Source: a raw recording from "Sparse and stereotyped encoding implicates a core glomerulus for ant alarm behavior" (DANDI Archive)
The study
The authors image odour-evoked calcium signals in the antennal lobe of living clonal raider ants (Ooceraea biroi), giving alarm pheromones, general odorants or paraffin oil (negative control), to ask how alarm pheromones are represented across glomeruli and how alike this is between individuals.

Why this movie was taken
It is one of many recordings across ants and odours, not chosen for what it shows. The ant is a clonal line B worker, 97-104 days into adulthood, expressing GCaMP6s in olfactory sensory neurons (ObirOrco-QF2, 15xQUAS-GCaMP6s; also ie1-DsRed). The right antennal lobe is filmed; up is lateral, right is anterior, but the picture may be rotated or mirrored. 3% 6-methyl-5-hepten-2-one is given from 2.3 to 7.3 s. Left: GCaMP6s fluorescence, dim planes brightened. Right: rise over the first two volumes, black 0% or less to white +150%; falls are not shown. Both are maximum projections of 8 of 33 planes (35-140 µm deep, 15 µm apart), so depth is lost. There are 40 volumes, about 1.2 s apart, 0-47.18 s; 0.385 µm per pixel. Sideways movement was cancelled plane by plane; depth drift and bleaching were not corrected, and movement can cause speckle, patches or bright edges on the right. No glomerulus is labelled.

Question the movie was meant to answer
Does fluorescence in the antennal lobe change around this odour stimulus and, if so, where, when and for how long?

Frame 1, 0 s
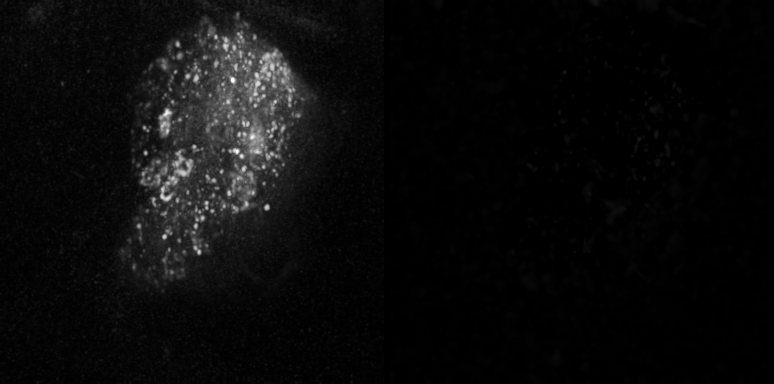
The antennal lobe, the ant's first olfactory relay, is at its pre-odour baseline here. Olfactory sensory neurons in the antenna each use an odorant receptor together with the co-receptor Orco, a ligand-gated cation channel. In insects generally, axons of neurons sharing a receptor converge on the same glomerulus; clonal raider ants have about 500 glomeruli. An effective odorant depolarises the neurons, spikes reach their terminals, and calcium enters through voltage-gated channels and drives transmitter release onto projection and local neurons. Because GCaMP6s is restricted to Orco-positive neurons, it reports this sensory input rather than the lobe's output.

The labelled axons fill a compact lobe with a narrower extension, and several rounded, ring-like outlines probably mark glomeruli with terminals concentrated at their rims. The many bright puncta may be axonal swellings or accumulated indicator, so brightness alone does not identify active glomeruli. The rise map is nearly empty, as it must be while this volume helps define the baseline; its faint flecks are probably noise or slight movement.

At 2.3 s the ant will receive 6-methyl-5-hepten-2-one, a volatile ketone that some ants use as an alarm signal. The test is whether it recruits few glomeruli or many, and for how long.

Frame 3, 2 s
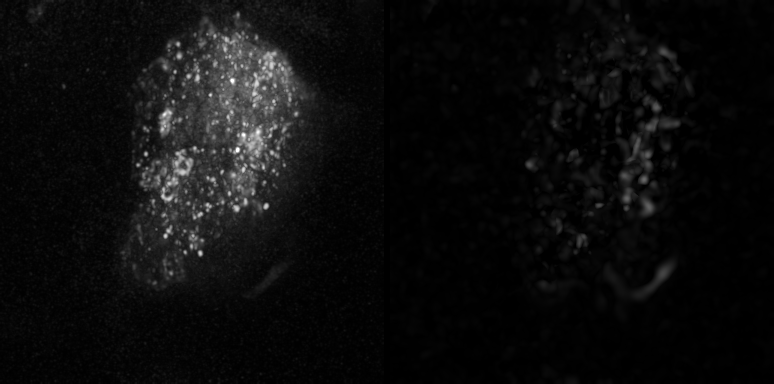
The brain has probably shifted slightly just as the odour arrives, so this volume, the first to fall around valve opening at 2.3 s, does not yet show a clear olfactory response. The rise map was bound to jump here, because the first two volumes define its baseline, but the fluorescence also changed its pattern more than it had between those two. The rises are scattered streaks and patches across the lobe, strongest in a string along one side.

Calcium entering sensory terminals could produce patchy rises, and a few glomeruli may be starting to respond. However, a curved structure outside the lobe, faintly V-shaped before, now appears as a brighter oblique band, and many puncta inside the lobe changed together. Tissue moving in depth explains both; olfactory terminals should brighten only within their glomeruli. Muscle contraction or haemolymph pumping could move the brain, either by chance or as a reaction to the ketone. With only two volumes before the odour, the coincidence in time says little about which. True odour input should consolidate into rounded, glomerulus-sized areas that persist over the following volumes.

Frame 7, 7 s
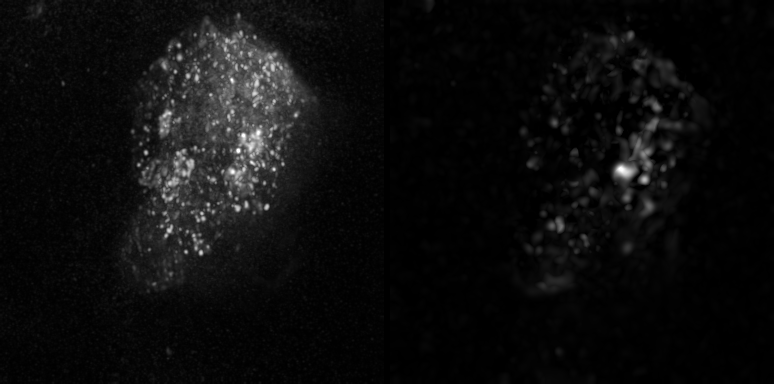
One rounded, glomerulus-sized area may be receiving odour-driven input, but the brain moves just as its signal peaks. This spot, about 7-9 µm across in the string of patches noted earlier, has risen by roughly a quarter at 4 s, nearly vanishes at 5 s, returns at 6 s and becomes by far the strongest rise at 7 s, near odour offset, averaging more than 80%. If real, it would mean that axons sharing a ketone-sensitive receptor are loading their terminals with calcium while most of the lobe stays quiet. In the same volume a cluster of terminals a little farther along the string brightens by about a seventh in the fluorescence, too little yet to stand out.

The dip argues for caution: steady ketone drive should build up rather than almost disappear at 5 s and return at 6 s. The band outside the lobe holds through 6 s, so the earlier shift was sustained, then fades at 7 s as the ring-like outlines in the lobe lose definition and puncta change. That points to a second displacement in depth, which could have exaggerated or created the peak. A response that is seen again at the same tissue position after this movement would be more convincing.

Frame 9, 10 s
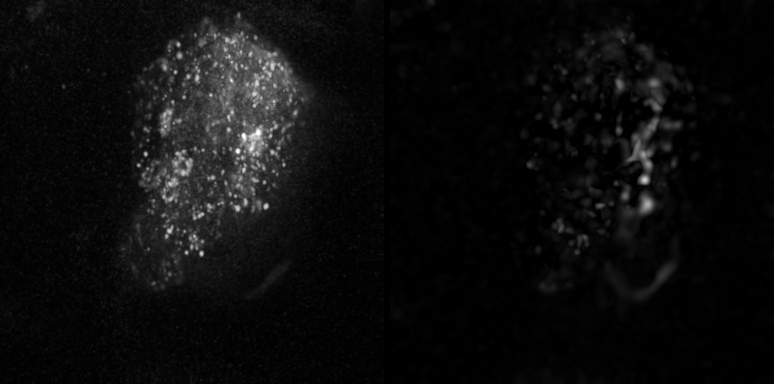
The strongest candidate for odour input fades quickly after the ketone ends: the rounded area that peaked at 7 s is less than half as strong at 8 s and essentially gone by 10 s. Terminals losing their ketone drive at 7.3 s could do this, because GCaMP6s signals can decay at 1-5 per second (PMC5138832), faster than the fall seen here. But the same spot had already nearly vanished at 5 s, and the band outside the lobe returns faintly at 8 s and is clearly V-shaped by 10 s. The brain is therefore probably shifting in depth again, and the movie does not separate clearing calcium from a spot carried out of the sampled planes.

A second rounded area, farther along the string toward the narrow extension, is weak at 7 s, strongest at 8 s and down by about a quarter at 10 s. Lingering calcium in sensory terminals might look like this. However, it flares together with a diffuse patch beside it and a bright curved edge at the extension's tip, and both weaken by 10 s as it does, so displaced tissue explains it at least as well. The streaks between the two areas have barely changed since early in the odour, which also suits displacement. Most of the lobe shows no coherent rise.

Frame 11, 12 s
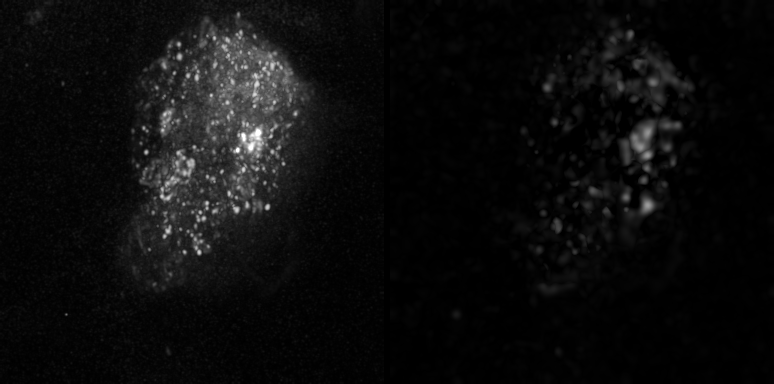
One cluster of sensory terminals begins to brighten between 11 and 12 s, nearly five seconds after the ketone ended, while the brain probably shifts in depth again. By 12 s the V-shaped band outside the lobe has almost vanished, the oblique streaks have gone from the rise map, and a ring-like cluster of puncta lights up in their place. Movement could do this by bringing bright terminals into the sampled planes. Yet most of these puncta were already visible in the fluorescence at 10 and 11 s in much the same arrangement, so at least part of the change is probably the same axon terminals gaining calcium.

The second rounded area behaves differently. It strengthens from 10 to 11 s as a curved edge brightens at the tip of the narrow extension, then loses about a third of its signal by 12 s as that edge fades. Calcium in olfactory terminals should not follow a structure at the other end of the lobe, so this area is more likely displaced tissue, although some signal remains. Neither area yet shows the smooth decay expected after odour offset.

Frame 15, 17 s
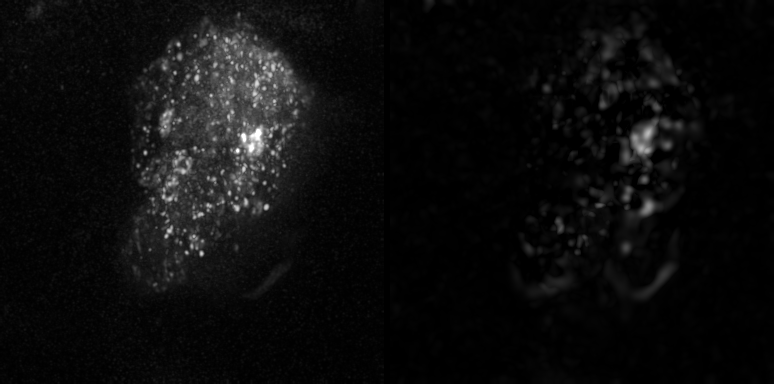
A single glomerulus-sized group of sensory terminals fills in by 13 s and keeps most of its signal to 17 s, almost ten seconds after the ketone ended. It averages about 60% above baseline at 13 s and 52% at 17 s, a much slower loss than GCaMP6s would impose if firing had stopped. Its puncta keep their arrangement as they brighten. At 17 s the rest of the lobe closely resembles its appearance at 10 s, when this area was only about half as raised, so a fixed offset in depth explains the change less well than calcium building up in the terminals. It lies in one of the lobe's brighter regions, but most of the brightest puncta at baseline are elsewhere. Lingering ketone or firing unrelated to the odour could sustain it.

A smaller rounded area nearer the narrow extension persists too, but fluctuates: it strengthens at 15 and 16 s and weakens at 17 s. The brain probably moves again over the same volumes, as the extension's curved edge returns at 16 s, the V-shaped band is clear by 17 s and the ring-like outlines blur. The larger area holds through this, so it is the better candidate for a real calcium rise.

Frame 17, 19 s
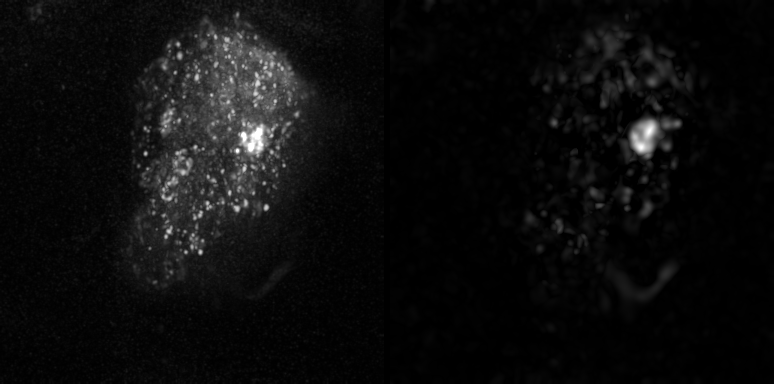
The single glomerulus-sized area probably gains calcium in a new step now, about 12 s after the ketone ended. It is steady from 17 to 18 s, then its rise climbs from about half to about 85% by 19 s as it becomes a compact, well-bounded body roughly 12 µm across, and its puncta brighten in place in the fluorescence too. Most of the lobe moves the other way: the curved edge of the extension disappears, nearby patches fade and the ring-like outlines sharpen, as if the tissue were returning to its position early in the odour. The area was only weakly raised then, so changed sampling alone is a poor explanation, although the faint V-shaped band shows that the tissue is not back at baseline.

The smaller area flares at 18 s and joins a neighbouring diffuse patch into a fork, together with a strong band outside the lobe and a bright extension edge. It falls by 19 s with the edge, more like moving tissue than calcium clearance.

One set of sensory axons may be firing in a new burst, spontaneously or from residual odour. So late a rise is not clearly tied to the stimulus; its decay will be informative.

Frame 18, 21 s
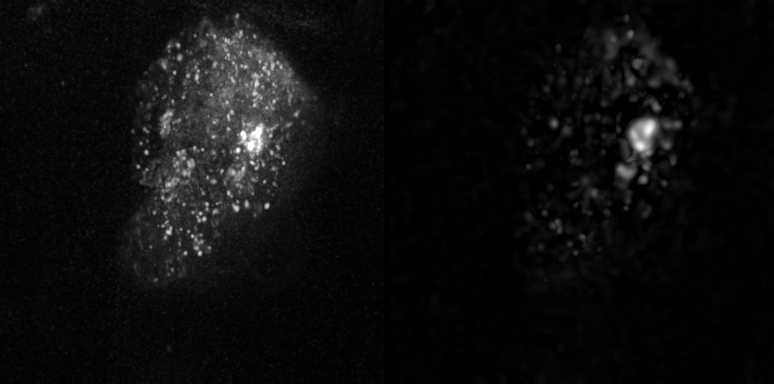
The probable glomerulus that brightened at 19 s keeps almost all its signal one volume later, even though the brain appears to move again. The V-shaped band outside the lobe disappears and the ring-like outlines lose their definition, so the tissue has left the position it held at 19 s. Through this shift the area keeps its rounded border and internal bright spots and barely dims. That fits calcium lingering in a convergent group of sensory terminals, or continued firing, better than puncta passing briefly through the sampled planes. One volume is too short to show a decay.

A smaller patch beside it, toward the narrow extension, brightens in both the rise map and the fluorescence. It lies where the spot that peaked at 7 s lay, and the outside band was weak then too. A glomerulus could be firing again, but its return in a similar tissue state makes displaced tissue more likely, and suggests that movement contributed to the 7 s peak. It is now little more than half as strong as then, so a smaller odour-driven part of that peak cannot be excluded. The rest of the lobe shows no coherent input, more than 13 s after the ketone ended.

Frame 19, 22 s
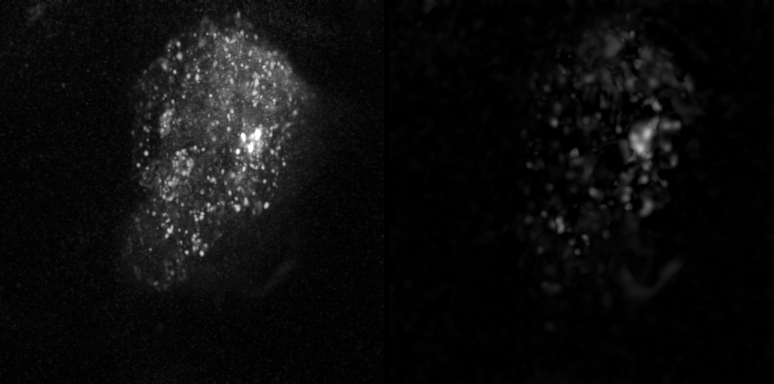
The probable glomerulus is losing signal, as falling terminal calcium would predict, but the brain moves again over the same interval, so this is not a clean decay. Within one volume its rise drops from about 84% to 52% and its rounded outline shrinks to a narrower, irregular shape, with two of its internal bright spots still visible. GCaMP6s could dim this much in 1.2 s once firing stops, yet clearing calcium should fade the terminals in place rather than cut away part of the border. At the same moment the V-shaped band reappears outside the lobe, a sign of a depth shift.

The smaller patch toward the narrow extension breaks up into weak fragments, which supports displaced tissue over recruitment of a second glomerulus. Faint, patchy rises across the broad end of the lobe have hardly changed. The area's resistance to movement, which I counted in favour of calcium at 21 s, is now weaker evidence.

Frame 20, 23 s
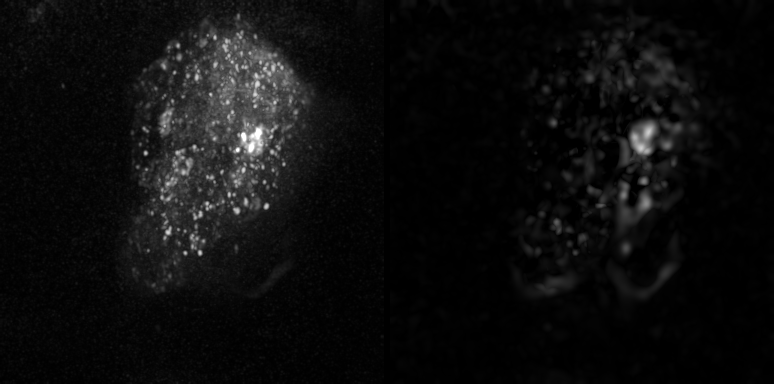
The probable glomerulus regains its rounded border within one volume but only part of its lost signal, so its dimming at 22 s was probably part movement and part real calcium clearance. Its rise recovers from about 52% to 64%, still well below the 84% of 21 s, while its internal bright spots remain. Renewed firing could refill the terminals, but other structures change with it, so the brain has probably shifted further in depth. The V-shaped band outside the lobe strengthens, the curved edge of the narrow extension returns, and a crescent appears along the area's border. Toward the extension, two bright spots become joined by a diffuse forked patch, the same trio as at 18 s, which looks more like displaced tissue than input confined to one glomerulus.

The area has now stayed raised through several shifts, about 16 s after the ketone ended. Ongoing firing in one group of sensory axons is the simpler reading, though depth shifts clearly change how much of it is seen. Neither ties it to the odour, and the rest of the lobe shows no coherent input.

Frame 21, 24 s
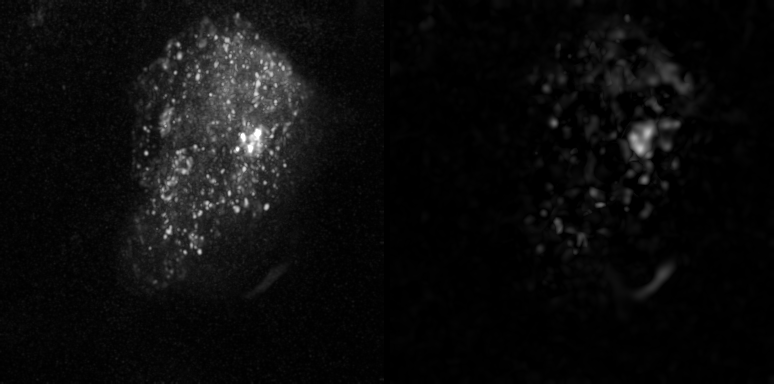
The brain probably shifts in depth again, and the probable glomerulus again keeps most of its raised signal. Within one volume the diffuse forked patch toward the narrow extension breaks into a few separate spots and the extension's curved edge vanishes. Outside the lobe, the V-shaped band is reduced mainly to one oblique limb, resembling its form near odour onset. Calcium in sensory terminals would not clear from the patch just as structures elsewhere change, so its loss supports displaced tissue.

The area tapers from a rounded to a more wedge-like outline, but its main internal bright spots keep their arrangement and brightness. The same axon terminals therefore probably remain in view, either still loaded with calcium by ongoing firing or sampled at a lasting depth offset. A neighbouring patch on its other side strengthens only modestly, too little to show that a second glomerulus has been recruited. About 17 s after the ketone ended, no decay links this signal to the odour.

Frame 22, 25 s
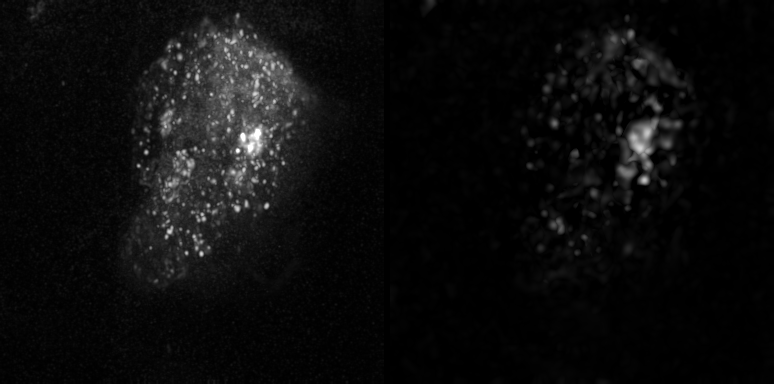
The brain has probably moved in depth again, and the antennal lobe still shows no sensory input clearly tied to the ketone, almost 18 s after it ended. The band outside the lobe, a single limb at 24 s, is now gone. In the same volume a rounded patch and a brighter spot strengthen beside the probable glomerulus, toward the narrow extension. Two newly active groups of axons could look like this, but the patch lies where one brightened at 21 s, when the band last disappeared, and where the strongest spot of the odour period peaked at 7 s as the band faded. The tissue has probably returned to a similar position, which again suggests that movement contributed to that 7 s peak. The patch now reaches only about half that strength, so some odour-driven calcium at 7 s remains possible.

The probable glomerulus goes from wedge-like back to a broader, rounder outline and brightens modestly, with its main bright spots in place. Its changing border therefore probably reflects which part is sampled. The persistent core is probably continued terminal calcium, though a contribution from a depth offset cannot be excluded.

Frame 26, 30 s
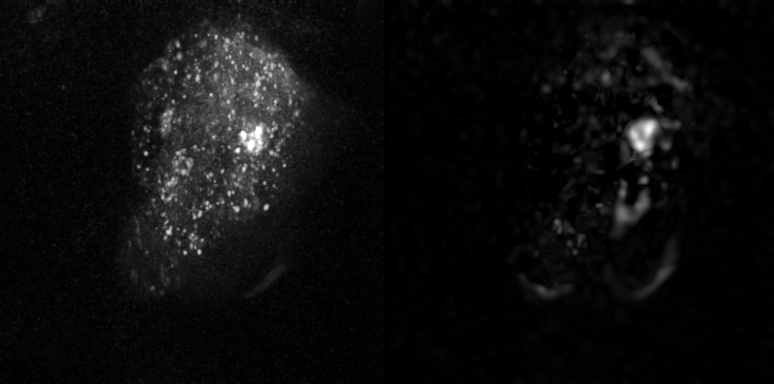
The probable glomerulus reaches its highest signal of the recording so far at 27 s and stays raised to 30 s, almost 23 s after the ketone ended, while the brain probably moves strongly in depth. Its rise climbs from about two-thirds at 25 s to over 90% at 27 s, holds at 28 s, dims to a wedge at 29 s and recovers at 30 s. The climb keeps the same internal bright spots, so a fresh bout of firing in its sensory axons is plausible. The quick reversal at 29 s comes beside moving tissue and is more likely changed sampling.

A diffuse forked patch starts to form toward the narrow extension at 29 s and is distinct at 30 s, together with a strong curved band outside the lobe and a bright edge around the extension's tip. A similar trio appeared at 18 and 23 s, so this is more likely a recurring tissue position than newly recruited axons. The rounded patch that strengthened at 25 s was already gone by 27 s, which also fits displacement.

The glomerulus is bright both with and without the strong band, so one displaced position cannot explain it; sustained terminal calcium fits better, but still shows no link to the odour.

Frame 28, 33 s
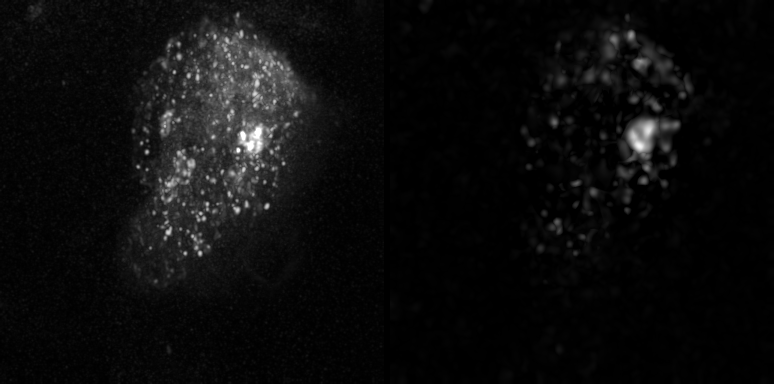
The brain probably shifts in depth again, this time largely between 31 and 33 s, yet the probable glomerulus hardly changes. The forked patch toward the narrow extension is already fading at 31 s and is gone by 33 s, along with the raised band outside the lobe and the bright edge at the extension's tip. Their joint loss supports the earlier reading of one recurring tissue position.

In the fluorescence, the structure outside the lobe is again a faint V, as before the odour, but the tissue is not back at its baseline depth. The lobe's own puncta resemble their arrangement at 21, 27 and 28 s far more than that before the odour. The glomerulus was strongly raised in each of those volumes and still is, with the same internal bright spots, which fits lasting calcium in one group of sensory terminals seen again from the same position. Small puncta show somewhat more rises than before, mostly in the broad end. Such scattered, simultaneous flecks suggest imperfect realignment rather than broad recruitment of glomeruli. More than 25 s after the ketone ended, no decay yet ties this signal to it.

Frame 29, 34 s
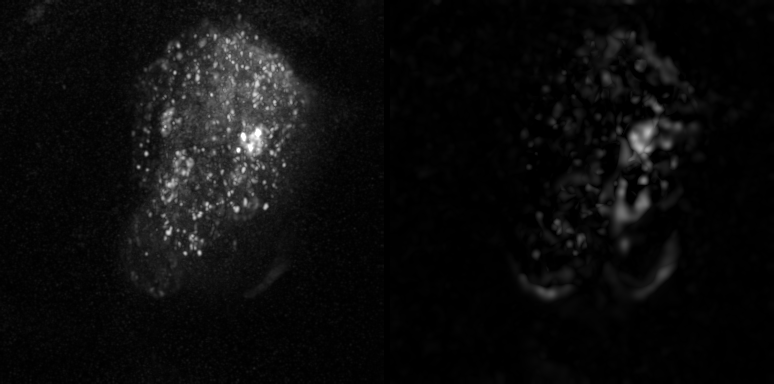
The brain probably swings back within one volume to the displaced depth seen at 23 and 30 s. The same trio returns together: the forked patch toward the narrow extension, the curved band outside the lobe and the bright edge around the extension's tip. In the fluorescence, the extension's rounded end also becomes easier to see. Another joint appearance, after those at 18, 23 and 30 s, makes newly recruited sensory axons a poor explanation for the forked patch. The small rises in the broad end weaken while others appear nearer the extension, which supports imperfect realignment rather than broad glomerular input.

The probable glomerulus dims by almost a third and tapers, but keeps its internal bright spots. Its terminals could be clearing calcium, but the simultaneous shift makes changed sampling more likely. It was rounder at similar brightness when this trio appeared at 23 s and much brighter at 30 s, so either the recurring positions are not identical or its calcium has fallen since. Some raised signal survives about 27 s after the ketone ended, still without an interpretable decay.

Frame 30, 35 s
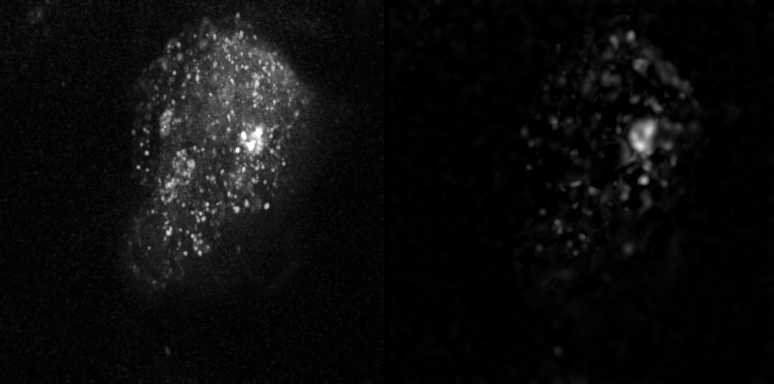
The brain probably leaves the displaced position again within one volume, and the probable glomerulus regains part of its signal as it does. The forked patch toward the narrow extension shrinks to two weak remnants, while the curved band outside the lobe and the bright edge at the extension's tip almost vanish. Structures inside and outside the lobe fade together, which calcium clearance from sensory terminals would not explain.

The glomerulus is brighter and fuller than at 34 s, with its internal spots in the same arrangement, so much of its dimming then was probably changed sampling. But the recovery is incomplete: the lobe now looks much as it did at 33 s, yet the rise averages about 69% rather than 82%. Calcium in its terminals may therefore be falling slowly beneath the movement.

In the fluorescence, the faint V seen before the odour and at 33 s is missing, so the match is not exact. About 28 s after the ketone ended, the persistent signal still has no demonstrable link to it.

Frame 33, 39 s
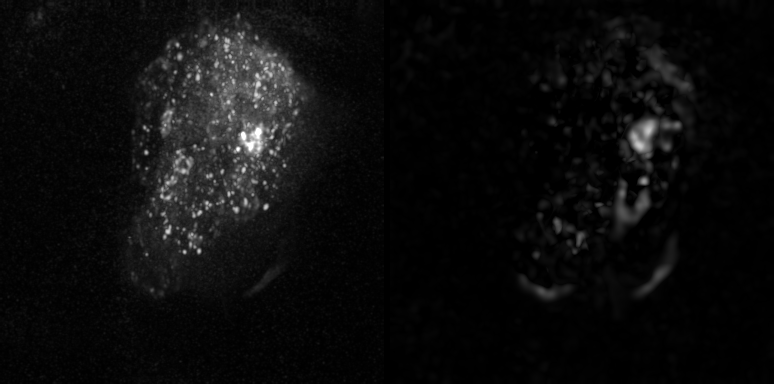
The brain probably swings into its recurring displaced position again, as at 18, 23, 30 and 34 s, while the probable glomerulus loses some signal but stays clearly raised about 31 s after the ketone ended. The forked patch toward the narrow extension returns faintly at 36 s, without a strong band or extension edge, is lost again at 38 s, then reappears fully at 39 s with both. The weak fork may mark an intermediate depth. Such repeated, irregular returns suit bouts of muscle contraction or haemolymph pumping, though one volume every 1.2 s is too slow to reveal a rhythm.

The glomerulus keeps its full outline and internal spots, but its rise slips from about 77% at 36 s to 68% at 38 s and 64% at 39 s, whereas it tapered in the similar position at 34 s. A loss spread over several volumes could be calcium slowly clearing from its sensory terminals, although changing depth could contribute. Small patches on its outer side, weak at 34 and 35 s, are raised again from 36 s. They were at least as strong at 19-33 s, so they are not newly recruited axons.

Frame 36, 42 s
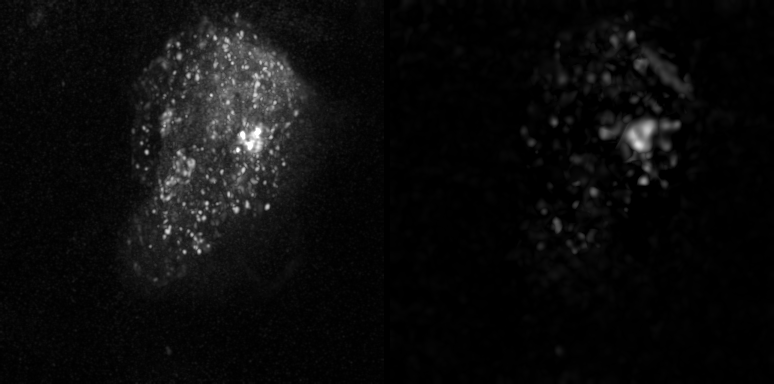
The brain probably rocks through several depths in under four seconds, while the probable glomerulus keeps its raised core almost 35 s after the ketone ended. The forked patch and the extension's curved edge vanish at 40 s, leaving one strong limb of the outside band, much as at 24 s. All three return at 41 s, with the band now a wider, fainter V, and are gone again by 42 s. The band can therefore appear without the fork, so these structures mark at least three positions rather than a simple swing between two.

The glomerulus narrows at 41 s, as with the trio at 34 s, then is full again one volume later with its internal spots in place. Terminals might refill with calcium that fast, but the timing favours changed sampling. A small patch on its inner side appears at 42 s; newly active axons are possible, though it arrives with the shift. The core's persistence still fits either sustained terminal calcium or a lasting depth offset, and shows no decay linking it to the odour.

